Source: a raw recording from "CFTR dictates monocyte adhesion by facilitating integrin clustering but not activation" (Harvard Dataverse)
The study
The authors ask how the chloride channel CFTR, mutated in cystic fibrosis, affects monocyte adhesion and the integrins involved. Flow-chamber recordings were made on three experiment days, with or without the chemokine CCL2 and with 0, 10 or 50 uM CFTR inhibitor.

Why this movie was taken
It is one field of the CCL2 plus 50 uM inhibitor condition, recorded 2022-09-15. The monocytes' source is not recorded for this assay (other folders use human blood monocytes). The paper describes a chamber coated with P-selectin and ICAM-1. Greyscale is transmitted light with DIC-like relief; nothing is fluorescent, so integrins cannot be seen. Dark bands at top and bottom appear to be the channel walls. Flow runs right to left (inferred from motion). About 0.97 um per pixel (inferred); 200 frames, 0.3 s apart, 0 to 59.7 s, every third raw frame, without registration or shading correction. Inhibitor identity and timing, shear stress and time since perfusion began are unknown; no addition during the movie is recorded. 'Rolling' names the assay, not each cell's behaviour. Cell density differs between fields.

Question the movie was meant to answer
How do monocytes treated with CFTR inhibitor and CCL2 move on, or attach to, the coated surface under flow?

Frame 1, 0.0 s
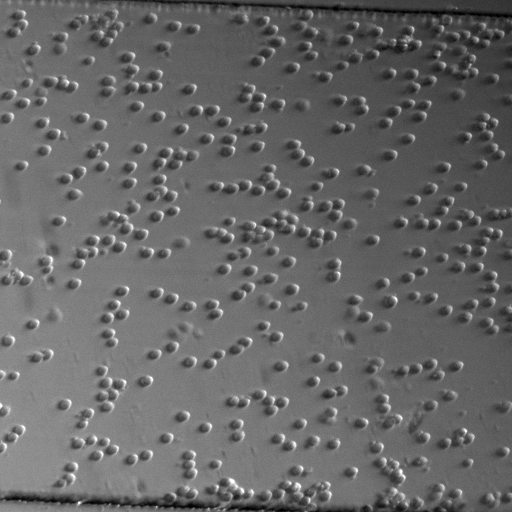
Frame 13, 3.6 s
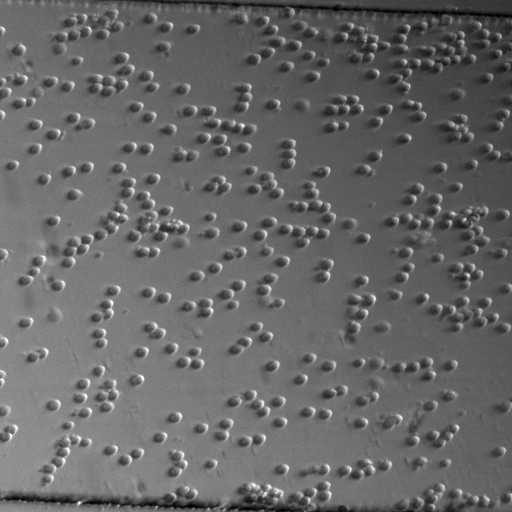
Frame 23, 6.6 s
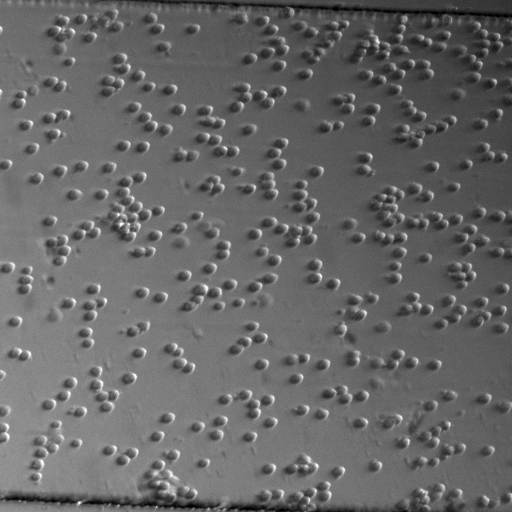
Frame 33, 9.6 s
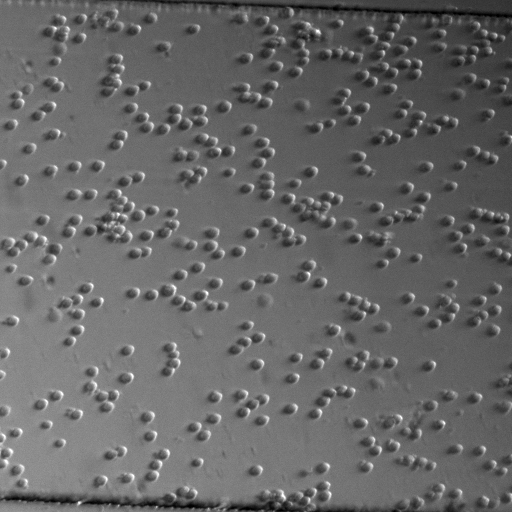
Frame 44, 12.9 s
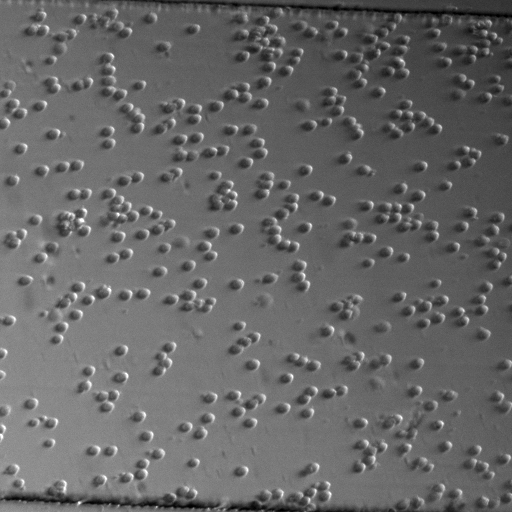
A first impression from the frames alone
Monocyte groups occupy one spot on the coating for the whole minute while successive heaps form, leave and re-form there. The notes treat these pile-ups as separate collisions. Across the contact sheets a small group sits at essentially the same place throughout: at 0 s, in the dense mass of 6.6-10.2 s, under the overridden barrier at about 18.6 s, and in the groups at 25.5-30.9, 42.6-45.6, 48.6-54.3 and 59.7 s. Established: arrested leukocytes can catch later ones through PSGL-1/L-selectin contacts. Inference: one or a few firmly held cells, or a patch of denser coating, act as a fixed pinning site, so capture has a spatial memory. The sampled frames do not prove that the same cells stay there.

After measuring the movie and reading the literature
Two stuck cells persist while piles roll past
In one movie, two white blood cells stayed at one spot for the whole minute while piles of rolling cells reached them and moved on, and the tracked cells beside them stopped no more often than cells elsewhere.

Three limits come first. The decisive experiment, washing the cells off and staining the coating, cannot be run on a movie. Tracking breaks inside heaps, so short captures within them could be missed. Two measurements go against my reading: the strip just upstream of the spot is unusually crowded, and one of five heaps lingered there.

What is seen is simple. Monocytes roll slowly to the left, and one pair of cells stays in place for all 200 frames. It appears in every quarter of the movie and as unbroken lines in the kymograph, with shifts of at most one pixel in the frames where it can be matched and no stage drift. That they are the same cells across 0.3 s gaps is inferred. Many other cells in this field are also static, as are some in all five other movies opened.

The first reader proposed that this pair, or the coating beneath it, repeatedly catches cells. Heaps do reach it. Of 14 heap ridges traced in its lane, five reached the pair's position; four ran on past it, and one pressed against it for about five seconds and then left. Strong motion there lasted no longer than elsewhere in the lane. For about 6.6 s the pair stood almost bare.

My first test of holding left out cells that scarcely moved, so I repeated it without that filter. One of 22 tracks beside the pair was held for three seconds or more, against 30 of 512 far from static cells. Neighbours were a little slower than far cells, -0.63 against -0.73 px per frame, but that is ordinary for this lane. The same measure finds a slow spot near x=335 (46% held), so it can detect holding. Twenty-two tracks cannot exclude a modest effect, and one of five other movies did show more holding beside static cells.

The upstream strip holds 1.91 cells against 0.92 downstream, in the top 1-2% of its row, yet cells in it move at the row's median speed. The strip was chosen after seeing the data. Pooled static positions show a similar difference here and in one of five other movies, with detection equal on both sides; its cause is untested.

Medians favour fixed objects and could hide brief exchanges, but the frame-by-frame kymograph agrees. Showing selected stills could make an ever-present pair plus passing heaps look like re-formation at one spot; that probably produced the first impression. Every third raw frame is available, so contacts shorter than 0.3 s are lost.

The nearest paper opened, PMC3281875, describes capture downstream of an adherent neutrophil. The source paper could not be read. I rate this as ordinary: an arrested pair in a busy lane, with no capture memory shown.

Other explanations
(1) The pair captures later cells (secondary tethering). Predicts held neighbours: 1 of 22 versus 30 of 512, so not shown, but 22 tracks cannot exclude a modest effect and tracking breaks inside heaps. For it: one lingering heap, upstream crowding. About 15%.
(2) Denser coating patch. Speed nearby is ordinary for the lane (23% of 103 positions slower). The needed test, washing off and staining P-selectin and ICAM-1, cannot be run here. About 7%.
(3) Artefact: no drift; the pair has ordinary cell relief; pasted cells are recovered equally on both sides (99.5%). About 3%. The blurred companion may be debris.
Upstream/downstream difference: pooled over 37 static positions, upstream is near the null (0.315 vs about 0.30) and downstream is reduced (0.214), which suggests a shadow behind an obstacle; mechanism untested.

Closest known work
PMC3281875 (opened, passages), the nearest: it reports that moving tumour cells tend to be captured on the downstream side of an adherent neutrophil. Same: a fixed cell affects passing cells. Differs: cell types, capture of pairs, and the side; here crowding is upstream and no capture is shown.
PMC13685610 (opened, passages): same group, integrin clustering; not spatial sites.
PMC5663538 (search opening only): rolling persistence on selectins.
Left as new: only a modest upstream/downstream density difference around static monocytes, in 2 of 6 movies, not found in the passages read.

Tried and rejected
Mobile-cell count within 25 px: 96th percentile of field, 86th on its row. Heap-motion maps: anchor in the 98th percentile of the field but part of a lane. Heap-track speed selects moving heaps and has 8-14 samples per bin. My first held test excluded cells that barely moved, which favoured my reading; rerun unfiltered. Residence times in a check are shortened by broken tracks, and the 24 tracks there may include fragments, so I no longer rest the claim on them. The 'empty' control in a check was not empty. The x=335 spot, used as a positive control for holding, gave 46%. The >=8-cell heap map undercounts overlapped cells.

